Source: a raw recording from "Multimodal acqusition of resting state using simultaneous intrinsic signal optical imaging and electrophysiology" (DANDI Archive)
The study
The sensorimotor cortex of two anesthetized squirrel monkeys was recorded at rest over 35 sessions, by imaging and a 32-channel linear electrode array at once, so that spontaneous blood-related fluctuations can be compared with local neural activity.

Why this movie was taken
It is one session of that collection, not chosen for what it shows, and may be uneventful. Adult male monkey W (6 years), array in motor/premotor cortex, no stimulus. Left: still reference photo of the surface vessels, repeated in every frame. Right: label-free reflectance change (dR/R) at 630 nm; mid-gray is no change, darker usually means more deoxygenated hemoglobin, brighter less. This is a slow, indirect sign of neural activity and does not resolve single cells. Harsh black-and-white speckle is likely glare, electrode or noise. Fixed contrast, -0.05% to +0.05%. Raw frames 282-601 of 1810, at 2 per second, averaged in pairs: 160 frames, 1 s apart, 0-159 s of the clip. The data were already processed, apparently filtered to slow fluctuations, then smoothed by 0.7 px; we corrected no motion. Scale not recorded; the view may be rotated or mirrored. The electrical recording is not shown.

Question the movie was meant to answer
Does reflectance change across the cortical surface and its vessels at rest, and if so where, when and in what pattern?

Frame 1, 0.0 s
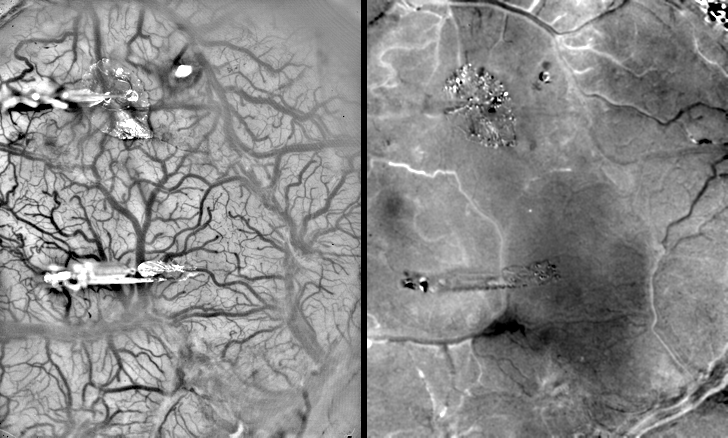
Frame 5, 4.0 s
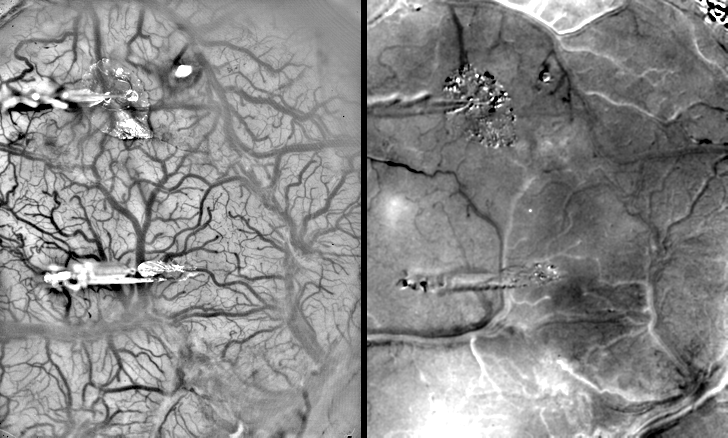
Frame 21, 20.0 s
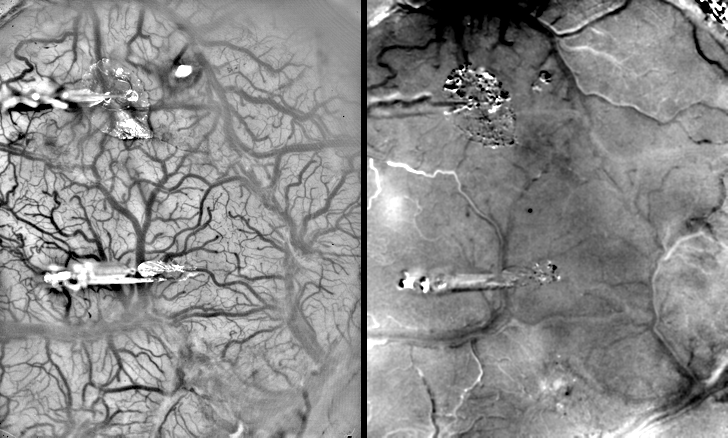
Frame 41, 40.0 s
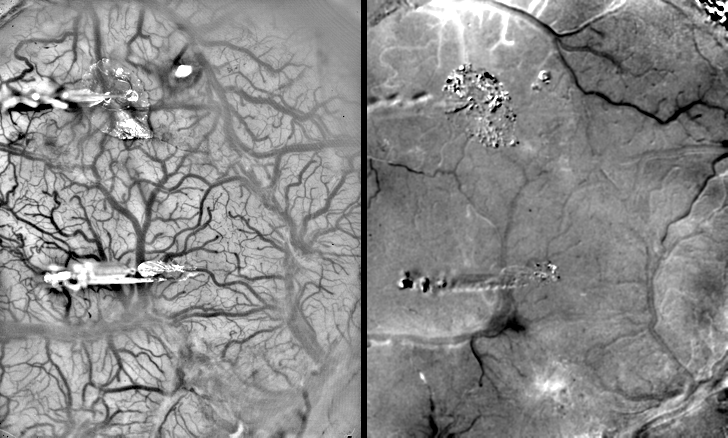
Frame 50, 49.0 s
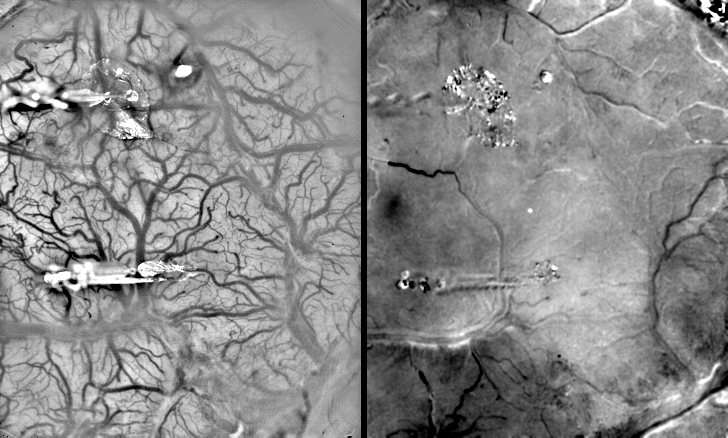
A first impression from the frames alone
One small cortical site repeatedly swings from strongly deoxygenated to brighter than baseline. Seen: the same smooth oval is dark at 0 s, 49-58 s (beyond the display range at 53-54 s), about 113 s, 127 s and 140 s. It is clearly bright near 20-22, 62, 86 and 131-133 s. Three of the later dark phases are only about 13 s apart, so it shifts from rare to frequent. Surrounding tissue does not match it in size or sharpness of swing. Inference: this could be one penetrating-arteriole unit with unstable supply, a focus of bursting neural activity, or a small volume with poor collateral flow. The bright phases without a preceding dark phase argue against a simple overshoot. It has no vessel texture, so a fixed optical source such as fluid, a membrane bulge or defocus remains possible.

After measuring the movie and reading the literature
A small cortex patch repeatedly darkens and brightens
In one resting recording of an anesthetized monkey, a small round patch of cortex swung between darker and brighter red-light reflectance about three times more than the tissue around it, probably one sharp example of the patchy blood fluctuations also seen at other places in other recordings of the same animal.

The cause cannot be tested with these files: there is no electrical trace, second wavelength, flow measure or unfiltered signal. What can be tested is whether the spot exists, and it does. At the left of monkey W's cortex, beside a long vein, one round patch swings about three times as much as the tissue around it (SD at least 0.030% against 0.010%), in four deep dark episodes near 53, 114, 126 and 140 s, with bright periods between. Three of the four are clearly local; the 126 s one is partly shared. It is the strongest smooth spot in this field. Clipping hides its true depth.

It belongs to the tissue rather than to the camera: the same pixel shows no oval in 5 of 5 other movies, displacement proxies are weak, and the vessel pattern inside the oval does not change with it beyond control patches. One field-wide vessel-contrast proxy did correlate (0.40).

It is not a permanent or unique site. After vessel-based registration, 0 of 2 same-animal movies show it as a sharp oval: one has a broad swing there, the other is quiet but partly obscured. Yet rec_16217873 holds a second sharp focus elsewhere, with five dark troughs, and rec_16217860 shows changing dark patches. The best spot in each other movie has a similar core-to-ring ratio (2.5-3.7), although not all were checked by eye. This favours one sharp case of patchy resting fluctuation.

Three of the first reader's inferences fail. Bright phases do not argue against overshoot: the data are band-limited, so zero is set by processing, and a simulated dark-only event acquires bright flanks of about 23-31% of its depth. The 12-14 s spacing is ordinary for this band, so 'rare to frequent' is unsupported. The distant right-hand pocket is no demonstrated partner: r 0.50, but chosen afterwards, and ordinary for the best of many sites (p 0.25). Excerpting and filtering could produce the apparent rhythm, flat bottoms and part of the brightening, but not a bump at one place.

I therefore infer a local haemodynamic event (about 87%), about equally likely to be driven by neurons or by local vessels. Local spontaneous haemoglobin oscillations are described in exposed human cortex (PMC6099526); what remains new is only this small, round, irregular instance. The record reports no results, and no paper on the dataset was found; the most relevant related title, Card & Gharbawie 2022, could not be opened.

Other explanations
1) Local vascular cause (vasomotion of one penetrating-arteriole territory, unstable supply), about 40%. For: round isolated patch, band includes vasomotion, strongly swinging surface vessels nearby, one vessel by the left edge covaries at r 0.57; a small vessel beside it is dark at 59 and 140 s. Against: that small vessel follows weakly (r 0.36-0.37) and not at 114 s; long vein r -0.13; no vessel enters the centre in the high-pass maps. Flow not measured. 2) Fixed camera or optics defect: about 2%, absent in 5 of 5 other movies. 3) Session-only fluid, membrane bulge or defocus: about 5%. A field-wide vessel-contrast proxy had r 0.40 with the focus, but this is measured away from the oval; the local test inside it is ordinary. 4) Motion: about 3%; proxies come from processed dR/R. 5) Processing: does not create a bump at one place, but explains flat bottoms, part of the bright phases and probably the quasi-period. 6) Interictal-like or injury focus: about 3%, untested; the site is about 75 px from the lower probe and no sharp focus was found there in two other sessions.

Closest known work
Nearest opened: PMC6099526 (passages), open human cortex, slow oxy/deoxyhaemoglobin oscillations confined to local regions, no stimulus. Same: local, spontaneous, both signs, similar band. Differs: regions mostly tens of square mm, often vessel-linked, near-sinusoidal, epilepsy patients. Left as new: only an instance, a small round, irregular patch in squirrel monkey. Others opened at passages: PMC12221400 (review of hypoxic pockets in mouse, tied to microcirculation, reduced by isoflurane); PMC12715225 (rat vasomotion driven by the arterial tree, hemisphere-wide or travelling, largely independent of neural activity); PMC10622145 (task-evoked darkening patches in macaque M1/PMd, awake); PMC5041163 (squirrel monkey S1, touch-evoked 630 nm darkening). Not opened: Card & Gharbawie 2022 (title only), possibly closer than all of these; PMC12340613 (capillary stalls, abstract only).

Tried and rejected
Outward propagation: annuli lag 0 s; outward crossing order is expected from amplitude scaling and fails at 137 s. Rare to frequent: ordinary intervals. Distant co-active partner: not significant over the far field. Local defocus: ordinary against 168 control patches. Draining vessel: weak, inconsistent. Motion: weak proxies. Fixed camera spot: absent. Registration failed twice (missing function; no output) before; rec_16217860 and rec_16217853 did not register reliably (NCC 0.30, 0.11) and rec_16217858 was not tried in a check. Only 160 clipped frames of 1,810 raw frames were available.

